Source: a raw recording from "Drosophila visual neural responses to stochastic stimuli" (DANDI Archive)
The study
The authors manipulate ion channel expression in single cell types of the fly's motion-detection circuit and ask how the timing of their signals relates to speed tuning. The direction-selective T4 cells receive excitation from Mi1 and Tm3 and inhibition from Mi4 and CT1.

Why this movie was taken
It is one of many recordings made to measure visual responses of circuit neurons in control and manipulated flies; it was not chosen for what it shows. A living female Drosophila with RNAi against the potassium channel slowpoke in Tm3 is imaged by two-photon microscopy (930 nm) in the optic lobe. Tm3 neurons carry GCaMP6f, brighter when calcium rises; the file label includes "Axons". One grey fluorescence panel with fixed contrast. The clip covers 0 to 59.69 s in 195 frames, each an average of 4 raw frames (about 0.31 s), so faster changes are blurred. Times assume the stated 13 Hz; the series header says 3 Hz, taken to be an error. Frames appear already motion-corrected, which can leave black margins and jumps; bleaching is uncorrected. Stripes or uniform flicker are probably stray stimulus light. Visual stimuli were used in the session, but those shown here are not stored. No scale; orientation may be rotated or mirrored.

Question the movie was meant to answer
How does calcium in these Tm3 neurons vary over time and across the field during a visual-stimulus session?

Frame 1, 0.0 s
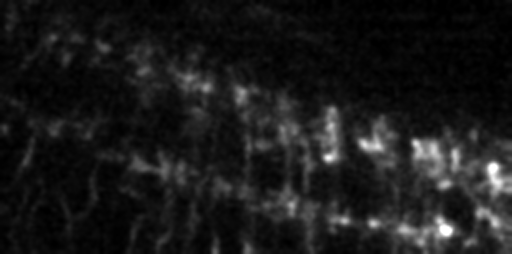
Tm3 neurons carry brightness-increment signals through the fly's visual columns. In other work, each cell takes input from lamina neurons, chiefly L1, in the outer medulla, runs an axon inward past arbors at set layers, and continues to the lobula. In the deepest medulla layer, M10, it releases acetylcholine onto T4 dendrites. Light-ON steps depolarize Tm3, and calcium entering through voltage-gated channels should raise GCaMP6f fluorescence. Slowpoke is a calcium-activated potassium channel that normally helps repolarize the membrane, so its knockdown could prolong or enlarge these signals and shift the timing T4 receives. The knockdown's effect cannot be judged here without control flies.

At this moment the Tm3 arbors form two roughly parallel bands of varicose, column-sized clusters, joined by thin neurites crossing between them, as expected of repeated columnar cells branching at two medulla layers. Which layers these are is uncertain; one is probably the M9/M10 output level. Fluorescence is uneven: a few swellings and short upright arbors at one end of both bands are much brighter, while those at the other end are dim. That could reflect higher calcium, but also stronger expression, more membrane or better focus there, and only changes over time can separate activity from these fixed differences.

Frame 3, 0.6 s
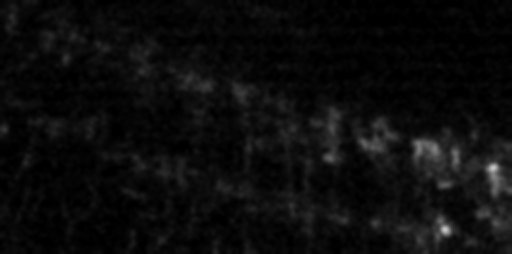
Calcium is probably falling together in the Tm3 cells of many columns. GCaMP6f fluorescence drops step by step over 0.6 s in both arbor bands and in the thin neurites between and below them, and the arbors mostly keep their shape and place. A shared fall suggests a wide-field cause, such as the end of a light increment or a darkening. In other work, darkening depolarizes L1, whose glutamate acts on Tm3 through chloride channels, with GABA receptors also contributing to ON selectivity (PMC6845231). Calcium entry would then stop, and pumps would clear what remains; the speed fits clearance plus GCaMP6f's own decay. The stimulus is unknown, so the trigger is a guess.

The loss is unequal: the deeper band and fine neurites fall to roughly 30 to 40% of their starting signal, while the largest bright-end arbor keeps about half. Thin processes have much surface for their volume and would clear calcium sooner, which is a plausible reason. Bleaching should be slower. The same few swellings and upright arbors stay brightest, so part of their excess is probably fixed, from expression or focus, rather than activity.

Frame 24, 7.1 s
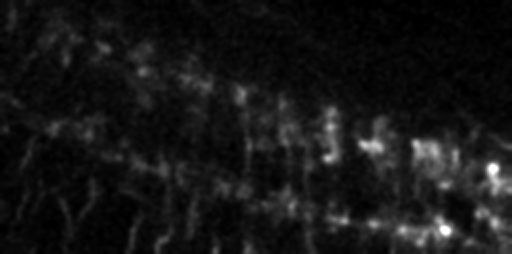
Calcium in the Tm3 population probably stays low for about 3 s, then rises abruptly across many columns. Fluorescence finishes falling by about 1.8 s, stays flat until 4.6 s, and about doubles between 4.9 and 5.2 s in both bands. It then dips at 6.2 s and climbs again by 7.1 s. This return rules out bleaching as the main cause of the fall. As the arbors brighten, the cell-free background also rises and begins to flicker, probably from stray stimulus light, so a wide-field visual stimulus is the likeliest cause of the renewed depolarization and calcium entry.

The rise is not quite synchronous. Fine neurites and clusters toward the dimmer end show it first, at 4.9 s, and are near full strength at 5.2 s, when the bright-end arbors are only about halfway and the upright bar lags further. Thin processes may fill with calcium sooner, or those columns may be driven first.

One large arbor looks like a slanted bar during the trough and an arch before and after. Between 4.9 and 7.1 s the bar roughly doubles while the arch's legs rise about fourfold, so a strongly labelled but weakly responding process probably lies beside a strongly responding one.

The brightest round swellings nearly vanished in the trough, so less of their excess is fixed than I suggested.

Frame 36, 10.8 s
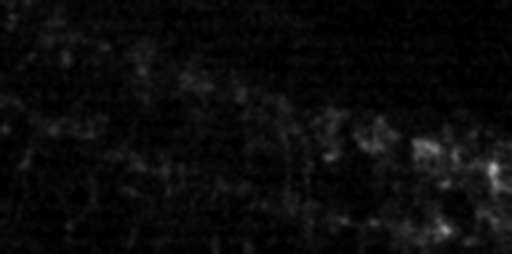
The Tm3 arbors hold a raised signal for about 2.5 s, strongest near 8.9 s, then lose it almost everywhere in about a second, as expected if depolarization ends, calcium channels close and pumps clear the rest. The background stops flickering at the same time, so the end of a stimulus is the probable trigger.

The loss has an order. By 10.2 s the fine neurites below the deeper band are down to less than half of their raised level and that band's middle stretch to about half, while the bright arbors, and the clusters at the far dim end of the outer band, barely change; those collapse by 10.8 s. Because both ends of the outer band hold on together, this is not a wave passing across columns. Thin axons probably clear calcium faster than thick, heavily filled arbors, and drive could also differ between layers.

The large arch looks like a slanted bar again because its legs lose more than half their signal while the bar loses less. The fine neurites keep their courses, so a change in depth is not needed to explain it.

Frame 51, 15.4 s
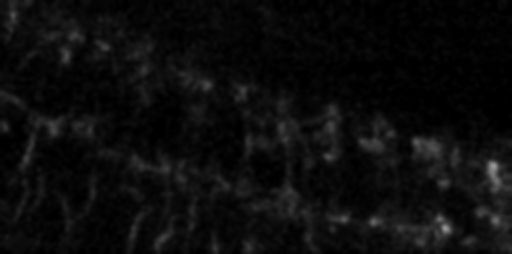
The Tm3 arbors go through a second trough and begin to recover, their axons first. The bright arbors keep fading until about 12.5 s, so their collapse was not complete at 10.8 s as I wrote. The first sign of recovery comes at 14.8 s, when the cell-free background also brightens, which suggests that stimulus light has returned.

By 15.4 s the neurites below the deeper band have regained about 60% of their raised-phase excess, while the deeper band has about a third or less and the large bright-end arbor less than a tenth. Thin neurites probably show calcium entry soonest because little volume must be filled, although weak early drive reaching some cells before others is also possible.

The large arbor's slanted bar is still at its trough level at 15.4 s, but the legs beside it have begun to rise, so it looks like a broad block. A neighbouring cluster that shows a ring in the trough fills in as its centre brightens. One neurite below the deeper band looks clearer at 11.7 to 12.3 s while the bright arbors still fade; whether that is calcium in a single axon or a small local shift cannot be told.

The two troughs lie roughly 10 s apart, too few to call a rhythm.

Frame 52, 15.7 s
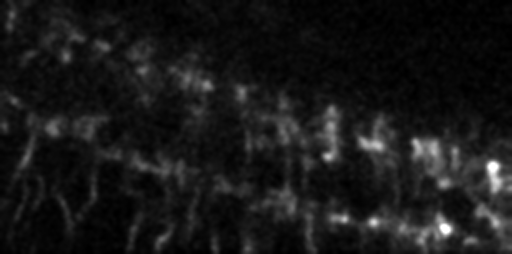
The Tm3 arbors at the bright end now regain their signal, brightening almost threefold in 0.3 s as calcium enters across many columns. Whole-field fluorescence doubles in the same step. Clusters at the dimmer end also rise strongly, whereas the neurites below the deeper band, already well recovered at 15.4 s, gain proportionally less. So the order is thin neurites first and thick arbors second, as in the first recovery, but with a shorter lag.

Depolarization driven by a wide-field stimulus is the likeliest cause, and GCaMP6f can rise this fast. The large arbor turns from a blurred block into its two-legged arch because the legs gain about threefold while the slanted bar gains about twofold, and faint neurites beneath the arbors emerge as they brighten.

The round swelling reaches the display's ceiling and its branched tail appears. A neurite crossing between the bands and a process at the far dim end look weaker in this frame, but the crossing neurites as a group brighten, so a population-wide rise still fits. Without a calcium-independent marker, small movements cannot be excluded.

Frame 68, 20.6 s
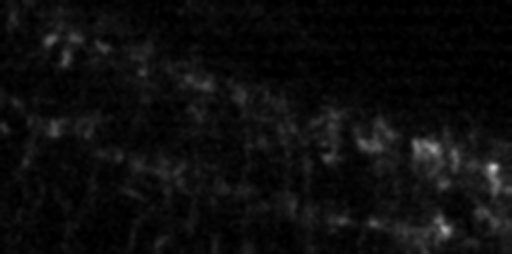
The Tm3 arbors hold a raised signal from about 17.2 to 19.7 s, then enter a third fall, losing much of it within 0.9 s. The falls begin near 0, 10 and 20 s, so a cycle of about 10 s is now plausible. That suits a repeated stimulus better than irregular body movement.

Depolarization probably ends at each fall, calcium entry stops and clearance takes over. By 20.3 s the neurites below the deeper band have lost most of their signal, while the arch and upright bar keep more than half; by 20.6 s the arch's legs are fading faster than the slanted bar beside them. Thin axons again clear first. A small group of clusters at the far dim end of the outer band stays clear at 20.6 s, against an equal fall in every column.

Earlier, at 16.6 s, both bands and the neurites dip together by roughly 30 to 50% and recover by 17.2 s. The arch and the round swelling with its tail keep their shapes, so a brief, shared fall in calcium entry is likely. The signal keeps fluctuating between frames through the raised phase, as does the background, so this dip may be one response to an unsteady stimulus.

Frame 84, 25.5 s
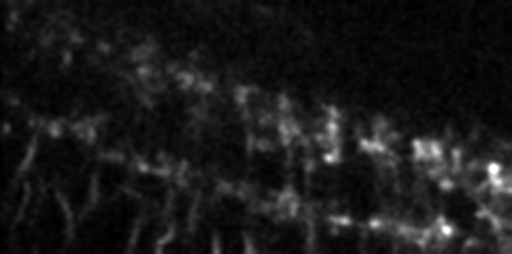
The Tm3 population completes its third fall and recovers abruptly. Both bands stay dim from about 21.5 to 24.9 s, then brighten nearly threefold within about 0.6 s, so that by 25.5 s the arbors, crossing neurites and neurites below the deeper band are all clear. Recoveries near 5, 15 and 25 s strengthen the roughly 10 s cycle and fit repeated wide-field stimulation, with depolarization reopening calcium channels. The steady background of the dim phase brightens at 25.5 s, as stray stimulus light would.

The neurites below the deeper band lead slightly, reaching about four fifths of their raised excess at 25.2 s while the bright-end arbors are near half. The far dim-end clusters of the outer band rise most slowly, and are still fainter than at 20.6 s while nearly everything else is brighter. They faded during the trough, so in this cycle they were late to fall rather than spared.

The same slanted bar returns in each trough. It is present in the raised phase too, but rises only about twofold while the arch's legs rise about fivefold. A strongly labelled, weakly responding neurite beside strongly responding ones explains the change of shape more simply than movement.

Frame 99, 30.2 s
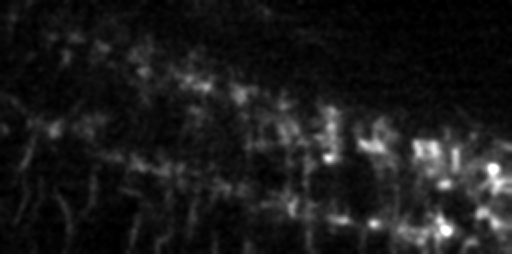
The Tm3 population stays in its raised phase, with calcium fluctuating in many columns together. Arbors in both bands and the neurites below the deeper band dim slightly by 26.5 to 27.1 s, recover by 27.7 s and are strongest near 28.6 s. The large arch stays two-legged and the upright arbor beside it stays a bar throughout, so a brief weakening of calcium entry, then renewed depolarization, is plausible. The loss is only about 15%, no larger than other changes between frames in the raised phases, so it need not mark a fixed moment in the cycle. The upright bar climbs more slowly than its neighbours, roughly doubling its excess between 25.5 and 28.9 s.

By 30.2 s the neurites below the deeper band and parts of that band are slightly weaker, while the arch, bar and round swelling hold their signal. The second fall began in this order, at about the same point in the cycle, so a fourth may be starting. Faster clearance in thin processes would give this order.

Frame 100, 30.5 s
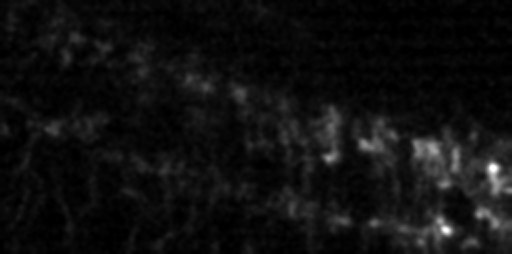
The Tm3 population now enters its fourth fall, and the roughly 10 s cycle holds, since earlier falls began near 0, 10 and 20 s. Within 0.3 s the neurites below the deeper band lose nearly all of their raised-phase excess and the deeper band loses more than half, while the large arch and upright bar keep about half and the round swelling keeps more.

The arch stays two-legged and the bar stays upright as they dim, so calcium is falling in place. Depolarization probably ends, calcium channels close and clearance takes over; a loss this quick is near the limit set by GCaMP6f's own decay. The graded order fits rapid clearance in thin axons and slower clearance, or an indicator closer to saturation, in thick arbors.

The far dim-end clusters of the outer band fall too, by more than half of their excess, so this fall is not spared at that end. The round swelling's branched tail thins to a single stalk as it dims, while its head stays near the display's ceiling, which could hide part of its loss.

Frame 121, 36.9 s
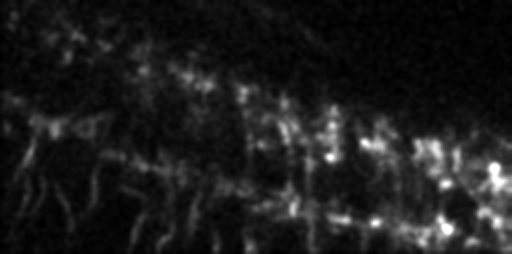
The Tm3 population completes its fourth fall, stays dim until about 34.8 s, then recovers more gradually than before. Recoveries near 5, 15, 25 and now 35 s make regular, wide-field stimulation the likelier driver of the 10 s cycle, and the background brightens again at 35.1 s as recovery starts.

This recovery comes in steps. Both bands regain roughly a third to half of their raised excess by 35.4 s, dip at 35.7 s, reach a further plateau from 36.0 to 36.6 s, and jump at 36.9 s, when the arbors and the neurites below the deeper band gain together. Repeated pulses of depolarization, each adding calcium through voltage-gated channels, would give such a staircase, and weak or unsteady drive at the start is another possibility.

The large arbor, a slanted bar from 32.6 to 34.8 s, is already two-legged but dim at 35.7 s. Its legs have doubled by then while the bar remains near its trough level, so the two are probably separate processes with different responses.

The dim end shows no lead this time, which weakens the idea of columns driven in sequence. Its outer clusters had already fallen by 30.8 s, together with the rest.

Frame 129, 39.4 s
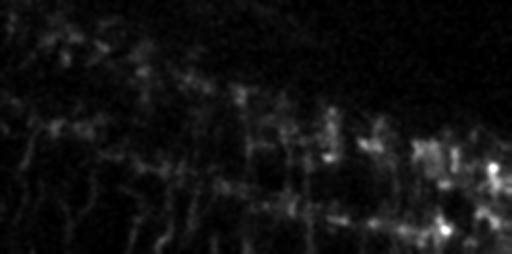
Calcium in the Tm3 population probably fluctuates within the raised phase, in both bands at once. The 36.9 s peak is followed by a loss at 37.2 and 37.5 s, rebounds at 37.8 and 38.8 s, and a deeper dip at 39.4 s, when whole-field fluorescence is about a third below the 38.8 s peak. The stacked, upright arbor in mid-field and its slanted neighbour lose much of their signal yet keep their outlines, which favours falling calcium over a shift of the tissue. The peaks weaken only slightly, so there is no strong sustained decline.

A shared change at this speed suits a stimulus whose brightness or contrast varies over time, although adaptation of the input could add to each decline. The dips and rebounds do not fall at the same points as in the earlier raised phases, so the cycle is not repeating exactly.

At 39.4 s the neurites below the deeper band fade as well, and the gap in the large arch fills in as its legs dim.

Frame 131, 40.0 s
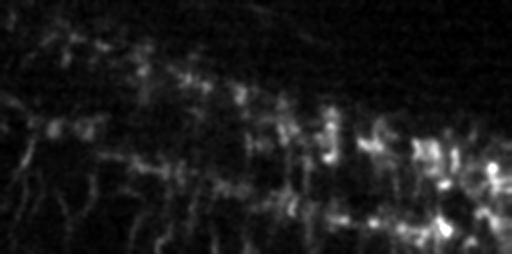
Calcium in the Tm3 population probably rises again, so the dip at 39.4 s was brief. The arbors begin to recover by 39.7 s and brighten more strongly by 40.0 s, in both bands and at both ends. Whole-field fluorescence gains about 60% over this 0.6 s. The stacked upright arbor, its slanted neighbour, the bar and the varicosity beneath the arch all gain signal while largely keeping their outlines, which fits renewed depolarization and calcium entry, perhaps from a brightening in the stimulus.

The arch's filled gap opens again as its two legs brighten, and fine neurites beneath the arbors become clear. Some neurites crossing between the bands and below the deeper band change less in single frames. Differences in local drive, noise in faint processes or small movements could cause that, but the shared gain across both bands is much larger.

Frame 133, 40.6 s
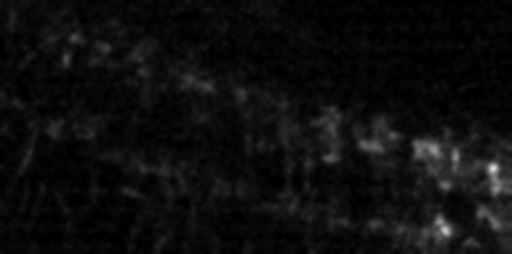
The Tm3 population begins its fifth fall on schedule, about 10 s after the fourth, so regular stimulation remains the likelier driver. The arbors dim by 40.3 s and again by 40.6 s, when whole-field fluorescence has halved. The upright bar, the mid-field arbors and the arch keep recognizable outlines, which fits the end of depolarization, closure of calcium channels and clearance at close to GCaMP6f's own decay rate. The round swelling also drops below the display's ceiling, exposing a loss that could have been hidden at 30.5 s.

The neurites below the deeper band lead again: at 40.3 s they have lost more than half of their excess and the deeper band nearly half, while the arch and bar have lost about a quarter. By 40.6 s those neurites are almost at trough level. The same order in successive falls supports faster clearance in thin axons.

The far dim-end outer clusters hold at 40.3 s but fall with the rest by 40.6 s, when they keep no larger a share than the arch. The arch's legs begin to merge with the slanted bar because they lose more signal, and the swelling's branched tail becomes a single stalk.

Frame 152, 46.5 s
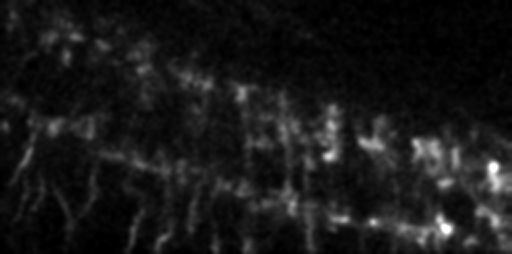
The Tm3 population completes its fifth fall, stays dim from about 41.5 to 44.6 s, and recovers by 45.5 s, on the 10 s schedule. Raised and dim phases each last roughly 5 s, as alternating stimulus epochs would predict. In other work, Tm3 responds transiently to 5 s full-field light flashes (PMC6845231), so a 5 s plateau suggests repeated brightening, such as motion or flicker, or perhaps prolonged depolarization after slowpoke loss; without controls, neither is established. The background flickers only in the raised phases, which favours an unsteady stimulus.

The neurites below the deeper band lead the recovery: at 45.2 s they are already near their raised level, both bands are at most about half recovered, the large arch about a fifth, and the far dim-end outer clusters have barely begun. Because the dim end is among the last here, thin axons responding quickly explain this better than columns driven in sequence.

By 46.5 s the arch, upright bar and mid-field arbors brighten further with little reshaping, consistent with continued calcium entry. The slanted bar is visible throughout the trough and the arch's legs overtake it as they respond.

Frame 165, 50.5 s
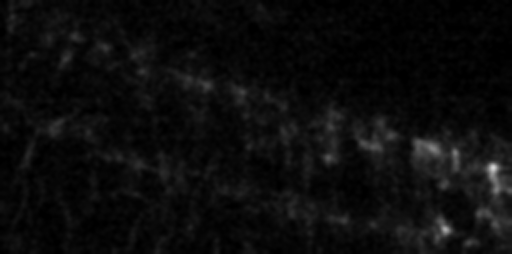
The Tm3 population holds its raised phase for another 3 s, then enters a sixth fall on schedule, so the roughly 10 s cycle has now kept time throughout and regular wide-field stimulation remains the likelier driver.

Within the raised phase, calcium probably rises and falls quickly in many columns together. Arbors in both bands dim by about a third at 47.7 s and recover by 48.0 s, and a similar single-frame loss follows at 49.2 s. The arch stays two-legged and the upright bar and branched swelling keep their shapes each time. Such shared fluctuations suit a flickering or moving stimulus, whose faster changes are blurred here, rather than one interruption at a fixed point in each cycle.

After 49.8 s, both bands lose most of their signal within about 0.7 s, as expected if depolarization ends and calcium is cleared. By 50.5 s the deeper band and the far dim-end outer clusters have fallen further than the arch, which keeps about a third of its excess. The arch's legs merge into the slanted bar as they fade, and the swelling's branched tail thins to a stalk, although the upright bar only dims.

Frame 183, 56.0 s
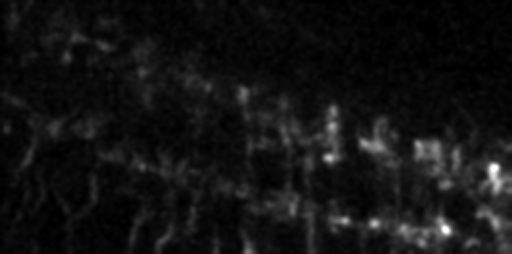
The Tm3 population completes its sixth fall, stays dim from about 52 to 54.8 s, and recovers from 55.1 s. Both bands rise clearly at 55.4 s and climb slowly to 56.0 s. Recoveries have now come near every 5, 15, 25, 35, 45 and 55 s, so a regular, wide-field stimulus remains the likelier cause, with depolarization reopening calcium channels.

The neurites below the deeper band, probably axons heading for the lobula, show the first rise. At 55.1 s they and parts of the deeper band have begun to clear, while the large arch still looks like a slanted bar and the upright bar is barely visible. Thin neurites could show calcium entry sooner because of their high surface-to-volume ratio. The bright-end arbors then regain their shapes by 56.0 s, ahead of the far dim-end outer clusters, so recovery does not spread from the dim end across the columns.

A process at the far dim end also looks clearer at 54.2 s, while most arbors are still dark, then fades by 55.1 s. It lasts too briefly, and is too faint, to read as either calcium or movement.

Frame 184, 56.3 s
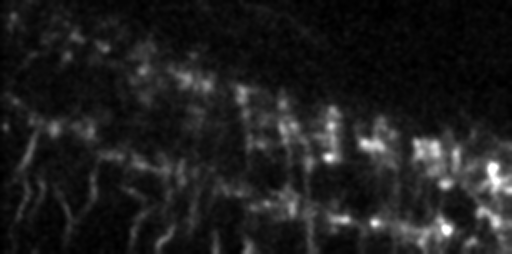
Calcium in the Tm3 population probably keeps rising as the sixth recovery continues, so the 56.0 s level was not yet its peak. Within 0.3 s, whole-field fluorescence rises by more than half, in both bands and most neurites below the deeper band, including the outer-band clusters toward the dim end, which more than double their excess. The upright bar, the varicosity beneath it and the round swelling's branched tail gain strongly while largely keeping their outlines, as in the last step of the 35 s recovery. This fits a pulse of depolarization and calcium entry across many columns, including those at the dim end. The cell-free background brightens in the same step, as it would if the stimulus brightened.

The arch's legs thicken and its gap narrows as they brighten, and more neurite becomes visible below the deeper band. A hooked neurite and one varicosity change their appearance, but these local changes are small beside the shared gain.

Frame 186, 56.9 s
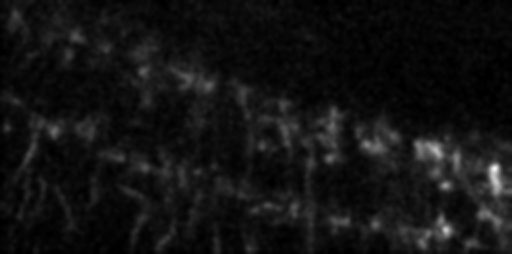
Calcium in the Tm3 population probably falls soon after its 56.3 s peak, too early in the raised phase to be the next scheduled fall. Whole-field fluorescence loses about a quarter by 56.6 s and more by 56.9 s, in both bands and the neurites below the deeper one. The arch stays two-legged, and the upright bar and the varicosity beneath it dim in place, which fits a brief loss of depolarization and calcium entry followed by clearance. Raised phases have fluctuated like this before, at no fixed time, so an unsteady stimulus is plausible, though whether this dip recovers is not yet seen.

The loss continues in the second step: the arch, upright bar and stacked mid-field arbor all keep falling, to roughly half of their 56.3 s excess or less. The round swelling narrows to a rod as its branched tail fades, while one neurite crossing between the bands stays clear. Faint and bright processes need not lose calcium at the same rate, so this does not require movement.

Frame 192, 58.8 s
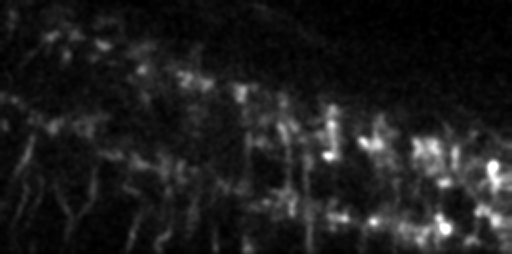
Calcium in the Tm3 population probably rises again, so the dip after 56.3 s recovers. The recovery comes in two parts. Between 57.2 and 58.5 s the bright-end arbors gain slowly and unevenly. Then, within 0.3 s, the stacked mid-field arbor, its neighbour, the arch and the varicosities of the deeper band brighten in place, along with outer clusters at the dim end, which gain about half again. That last step fits renewed depolarization and calcium entry across many columns. Its timing within the raised phase is not clearly shared with earlier peaks, so it looks like one more response to an unsteady drive.

The round swelling regains its head at 57.2 s, and the stacked arbor sharpens into a beaded column before brightening strongly, as its most responsive varicosities gain signal. Below the deeper band, two neurites appear to converge in a Y while a hooked one fades; such fine changes are too faint to assign to calcium or movement.

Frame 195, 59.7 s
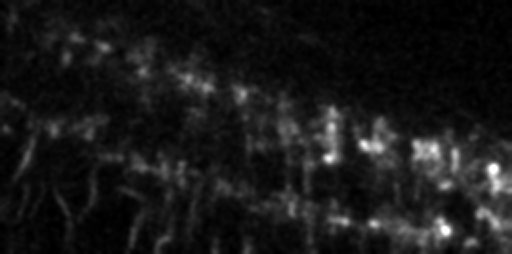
Calcium in the Tm3 population probably slips back from the 58.8 s peak but stays in the raised phase. Most of the loss comes by 59.1 s, when both bands dim together. The arch, upright bar and stacked mid-field arbor keep their outlines, then regain a little signal without returning to their 58.8 s level. A brief pulse of calcium entry followed by clearance fits, one of many shared fluctuations within the raised phases.

Below the deeper band, the hooked neurite looks clearer again and the Y's junction weakens. These are changes in faint processes, while the arbor bands as a whole keep their pattern.

The next scheduled fall, due near 60 s, is not clearly under way when the clip ends. The 10 s cycle therefore rests on six falls and six recoveries. Its regularity, its match to the flickering background and the fixed position of the labelled processes favour stimulus-driven calcium change over movement, but it says nothing by itself about slowpoke.

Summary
Tm3 neurons carry brightness-increment signals through the medulla and, in other work, provide probably excitatory, cholinergic input to T4 cells (PMC5435463). Depolarization opens calcium channels, so GCaMP6f brightens; when drive ends, pumps clear calcium and the signal decays. Here, column-sized arbors in two bands, with their neurites, alternated between raised and dim phases of roughly 5 s each. Falls began near 0, 10, 20, 30, 40 and 50 s, and recoveries came near 5, 15, 25, 35, 45 and 55 s. Most falls took under a second, and recoveries ranged from one abrupt step to a staircase of over a second. Signals fluctuated together across both bands within the raised phases. The dim-phase level drifted by only about 3%, so there was no obvious bleaching.

Regular wide-field stimulation is the likeliest driver. The cell-free background flickered in raised phases but was nearly steady in dim ones, as stray stimulus light would, and it was far too weak to account for the arbor signals. Two other slowpoke-knockdown flies and one with a different manipulation also cycled about every 10 s. Movement in depth is not needed: the same processes stayed in place, and none became dimmer on average when the population was raised.

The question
The movie largely answers it. Over time, fluorescence in the Tm3 population cycled about every 10 s, from a stable low level to one about two to six times higher, depending on the region. Across the field, nearly all columns and both bands changed together. The lowest gains were at the dim end and the largest were in the bright arbors. Timing also differed: in every fall the neurites below the deeper band lost signal before the large bright-end arbors, keeping about 15 to 30% of their excess in the first dimmer frame of falls two to six, against 40 to 65%. They also led most recoveries. The far dim-end outer clusters were late in some falls but not others, so columns were not driven in a consistent sequence. The stimulus itself is not recorded, and slowpoke's effect cannot be judged without matched controls: the one control clip opened showed no clear 10 s cycle, but what that fly saw is unknown.

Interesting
1. Tm3 signals stayed raised for about 5 s, although Tm3 usually responds transiently to 5 s flashes (PMC6845231). A flickering or moving stimulus, or prolonged depolarization after slowpoke loss, could explain this. Confidence is high for the plateau and low for its cause. Test: present single light steps to knockdown and control flies and compare decay, with voltage imaging.

2. Raised phases carried fast fluctuations shared across the field, with no fixed timing from cycle to cycle. They could be responses to a changing stimulus, blurred by averaging. Confidence is high that they are shared and moderate to low for the cause. Test: align unaveraged frames to the stimulus log.

3. Thin axons lost signal faster than thick arbors. Quicker clearance from a small volume, or an indicator nearer saturation in the arbors, could explain this. Confidence is high for the order and low for the cause. Test: brief pulses of different strength, comparing decay in axon and arbor.

4. A slanted bar dominated one arbor in every trough and a two-legged arch in every raised phase. The bar rose about twofold and the legs more than fourfold, so a strongly labelled, weakly responding neurite probably lies beside responsive ones. Confidence is high that the shape recurs and moderate for this explanation. Test: label single Tm3 cells and co-express tdTomato.

